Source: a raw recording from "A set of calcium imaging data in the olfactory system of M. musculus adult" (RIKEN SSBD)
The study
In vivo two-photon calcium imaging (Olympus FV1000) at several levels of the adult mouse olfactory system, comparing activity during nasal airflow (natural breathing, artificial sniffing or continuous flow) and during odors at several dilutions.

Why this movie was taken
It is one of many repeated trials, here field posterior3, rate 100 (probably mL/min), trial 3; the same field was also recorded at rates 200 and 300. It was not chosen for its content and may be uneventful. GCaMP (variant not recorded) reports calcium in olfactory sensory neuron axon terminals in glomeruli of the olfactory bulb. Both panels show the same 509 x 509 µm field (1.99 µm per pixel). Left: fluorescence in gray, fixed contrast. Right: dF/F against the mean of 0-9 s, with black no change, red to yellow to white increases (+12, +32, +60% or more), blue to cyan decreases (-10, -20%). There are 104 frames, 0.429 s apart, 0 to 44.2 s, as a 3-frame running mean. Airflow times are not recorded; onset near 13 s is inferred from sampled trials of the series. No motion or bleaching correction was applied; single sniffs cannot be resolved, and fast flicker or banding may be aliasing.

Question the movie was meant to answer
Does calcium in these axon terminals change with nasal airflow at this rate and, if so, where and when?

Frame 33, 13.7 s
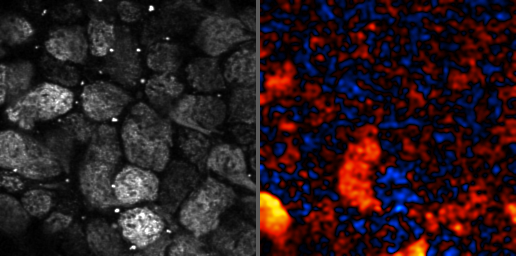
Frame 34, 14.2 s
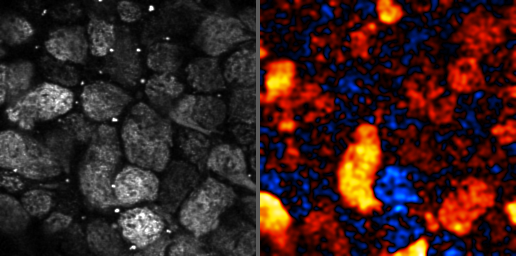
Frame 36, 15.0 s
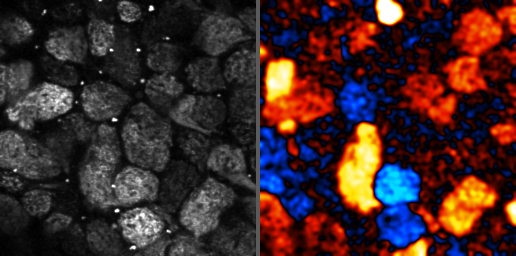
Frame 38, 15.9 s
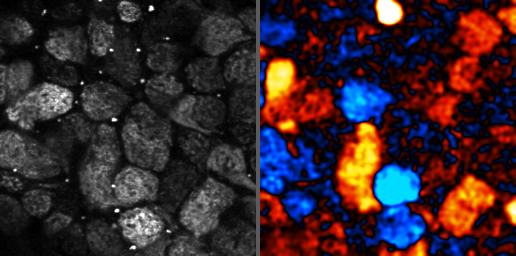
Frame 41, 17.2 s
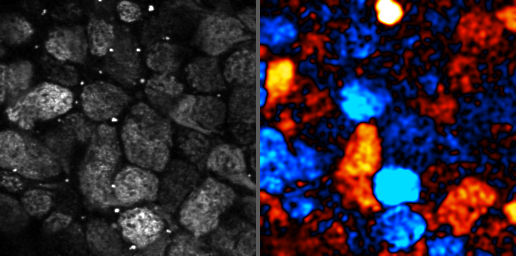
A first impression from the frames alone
Earliest responder fades first, then shows a second, long-lasting gain after the others collapse. Seen: it fills by 13.3 s, peaks near 14.2 s, drops quickly and sits at about baseline at 24.5 s. It then climbs by 27.5 s and remains raised beyond 38 s. The notes report the same course in four trials at this rate, and a loss at higher rates. Inference: an off-rebound after rate-dependent inhibition, or a rebound of receptor-neuron firing when drive stops. Its position at the field edge and dim baseline call for caution.

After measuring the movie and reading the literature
Airflow's first-responding glomerulus goes quiet, then rebounds
One patch of smell-nerve endings in the mouse brain lights up first when air flows through the nose, fades while the air still seems to be flowing, and brightens again for many seconds afterwards; in single trials with stronger airflow it went dark instead and recovered later.

Untested first: the cause. No spikes, voltage, flow log or drug trial comes with these files, and rates 200 and 300 rest on one trial each.

A glomerulus collects the axon endings of receptor neurons that share one odorant receptor (established knowledge). The dim glomerulus at the lower-left edge leads the other glomeruli compared by about one frame in 6 of 6 movies. In the main movie it peaks at +92% at 14.2 s, falls to +19%, dips to -2% at 24.5 s as others begin to decline, then rises to +28% and is still +19% over 38-44 s. This repeats in 4 of 4 trials at rate 100, and its second gain is the largest of 144 tiles in all four.

Drift is subpixel and registration changes nothing. The movie is a 3-frame running mean, so I undid it over the onset: the burst and early fall remain. The display does exaggerate one feature: peaks of 79 and 48% at rates 200 and 300 become 105 and 96%, against 123-140% at rate 100.

At 200 and 300 the burst is followed by a loss to -55 and -62%. Recovery is later: above baseline by about 36.5 s at 200, and not by 44 s at 300. The elongated glomerulus gains a dip and second rise at 300, and a small left-edge patch also bursts and then falls below baseline at 200 and 300.

The nearest known result is a 2024 study of the most odor-sensitive mouse glomerulus. Strong odor gave a burst, a loss below baseline and a rebound delayed by strength. The rapid adaptation was present in receptor-neuron terminals, persisted after GABA-B and D2 block, and was attributed to depolarization block. I infer the same here at about 45%.

Some measurements count against it. A glomerulus with no burst also deepens with rate and recovers later, so slow recovery is not specific to block. A weighted sum of other glomeruli leaves only 5.8 of 37.7 points of the late gain at rate 100. Many driven glomeruli just grow with flow. Slow receptor-level inhibition over lasting excitation is thus a close rival, at about 33%, and the first reader's 'off-rebound after rate-dependent inhibition' remains open as to mechanism.

What may be new is the stimulus: nominally plain airflow. The files cannot separate mechanical drive from trace odor. All movies appear to be one field in one animal, and the likely source paper could not be read. A decisive test would vary the duration of filtered airflow while recording receptor-neuron cell bodies in the nose, with terminal GABA-B and D2 receptors blocked.

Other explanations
1. Slow inhibition of the receptor neurons added to long-lasting excitation; about 33%. For: explains the dip then rise at offset simply. A purely inhibited glomerulus shows the same rate-dependent depth and slow recovery. A non-negative sum of other glomeruli gives R2 0.62, 0.81, 0.81 at 100, 200, 300, and at 100 leaves only 5.8 of 37.7 points of late gain. Against: at 300 the sum still misses the late loss by 16 points; another inhibited glomerulus (blueA) keeps nearly the same depth (-37, -39, -41%) and half-recovery (28.3, 28.7, 29.2 s).
2. Presynaptic inhibition in the bulb with rebound; about 15%. For: GABA-B and D2 receptors act on these terminals. Against: suppression outlasts airflow by 10-20 s at higher rates; in the odor case rapid adaptation survived their block. Untested here.
3. Neighbour or out-of-focus glomerulus mixed in; about 5%. The round neighbour has a post-airflow gain of 3-12% at rate 100, too small to supply 28-47%.
4. Motion, focus or display artefact; about 2%.
Whether the drive is mechanical or an odor trace in the air is undecided.

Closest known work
Nearest: PMC11633753 (opened, passages; Sci Adv 2024). The most odor-sensitive 'primary' glomerulus responds first to weak odor; at strong odor it peaks lower, drops below baseline and rebounds with a delay that grows with strength. Rapid adaptation is also seen in receptor-neuron terminals and attributed to depolarization block. Same: early response, loss below baseline, rebound delayed by strength. Differs: graded odor rather than nominally plain airflow; there the rebound follows strong odor, while here it is clearest at the weakest flow; the smaller peak is mostly an averaging effect here. What is left as new: the pattern under airflow alone.
PMC13116878 (opened, passages): airflow drives about 50% of glomeruli; receptor types differ in mechanosensitivity; no rebound in the passages read.
PMC9925048 (opened, passages): locust receptor neurons with an 'offset' motif, inhibited during odor and above baseline afterwards; no onset burst.
PMC7335155 (opened, passages): inhibitory responses in mouse glomeruli; no rebound in those passages.
PMC3027679 (opened, passages): nasal flow rate and rat bulb odor responses; mitral/tufted and field recordings.
PMC6597857 (opened, passages): receptor-terminal dynamics with single artificial inhalations.
Tadres 2022 (seen only in a reference list): depolarization block in olfactory sensory neurons.

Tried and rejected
- Edge motion: registration leaves the rate-100 traces unchanged.
- Scan-order artefact for the early onset: the right glomerulus on the same rows does not lead.
- Running mean as the source of the course: undone over frames 30-44; the burst, the lead and the early fall survive, the strong peak shrinking does not. The late gain lasts tens of frames, too long for a 3-frame mean.
- Detector offset: subtracting it leaves the course.
- My earlier claim that inhibited glomeruli are nearly rate-independent: withdrawn; it holds for blueA but not for the glomerulus at rows 22-40 or the neighbour.
- Automatic segmentation (28 segments): it merged this glomerulus with its neighbour and diluted the signal, so in the main movie no segment passed the thresholds. Across movies only the merged segment passed for early onset (3 of 6 movies). It passed for second gain in 2 of 4 rate-100 trials, and the elongated one at 300. The hand ROI is therefore the basis of the numbers.
- Uniqueness: at rate 100 it is the only region in the trial-averaged map search, but the left-edge patch also gains 2-21% after airflow.
- Not testable: rate-200 trial 1 and rate-300 trial 4 (five-movie limit); other airflow durations.

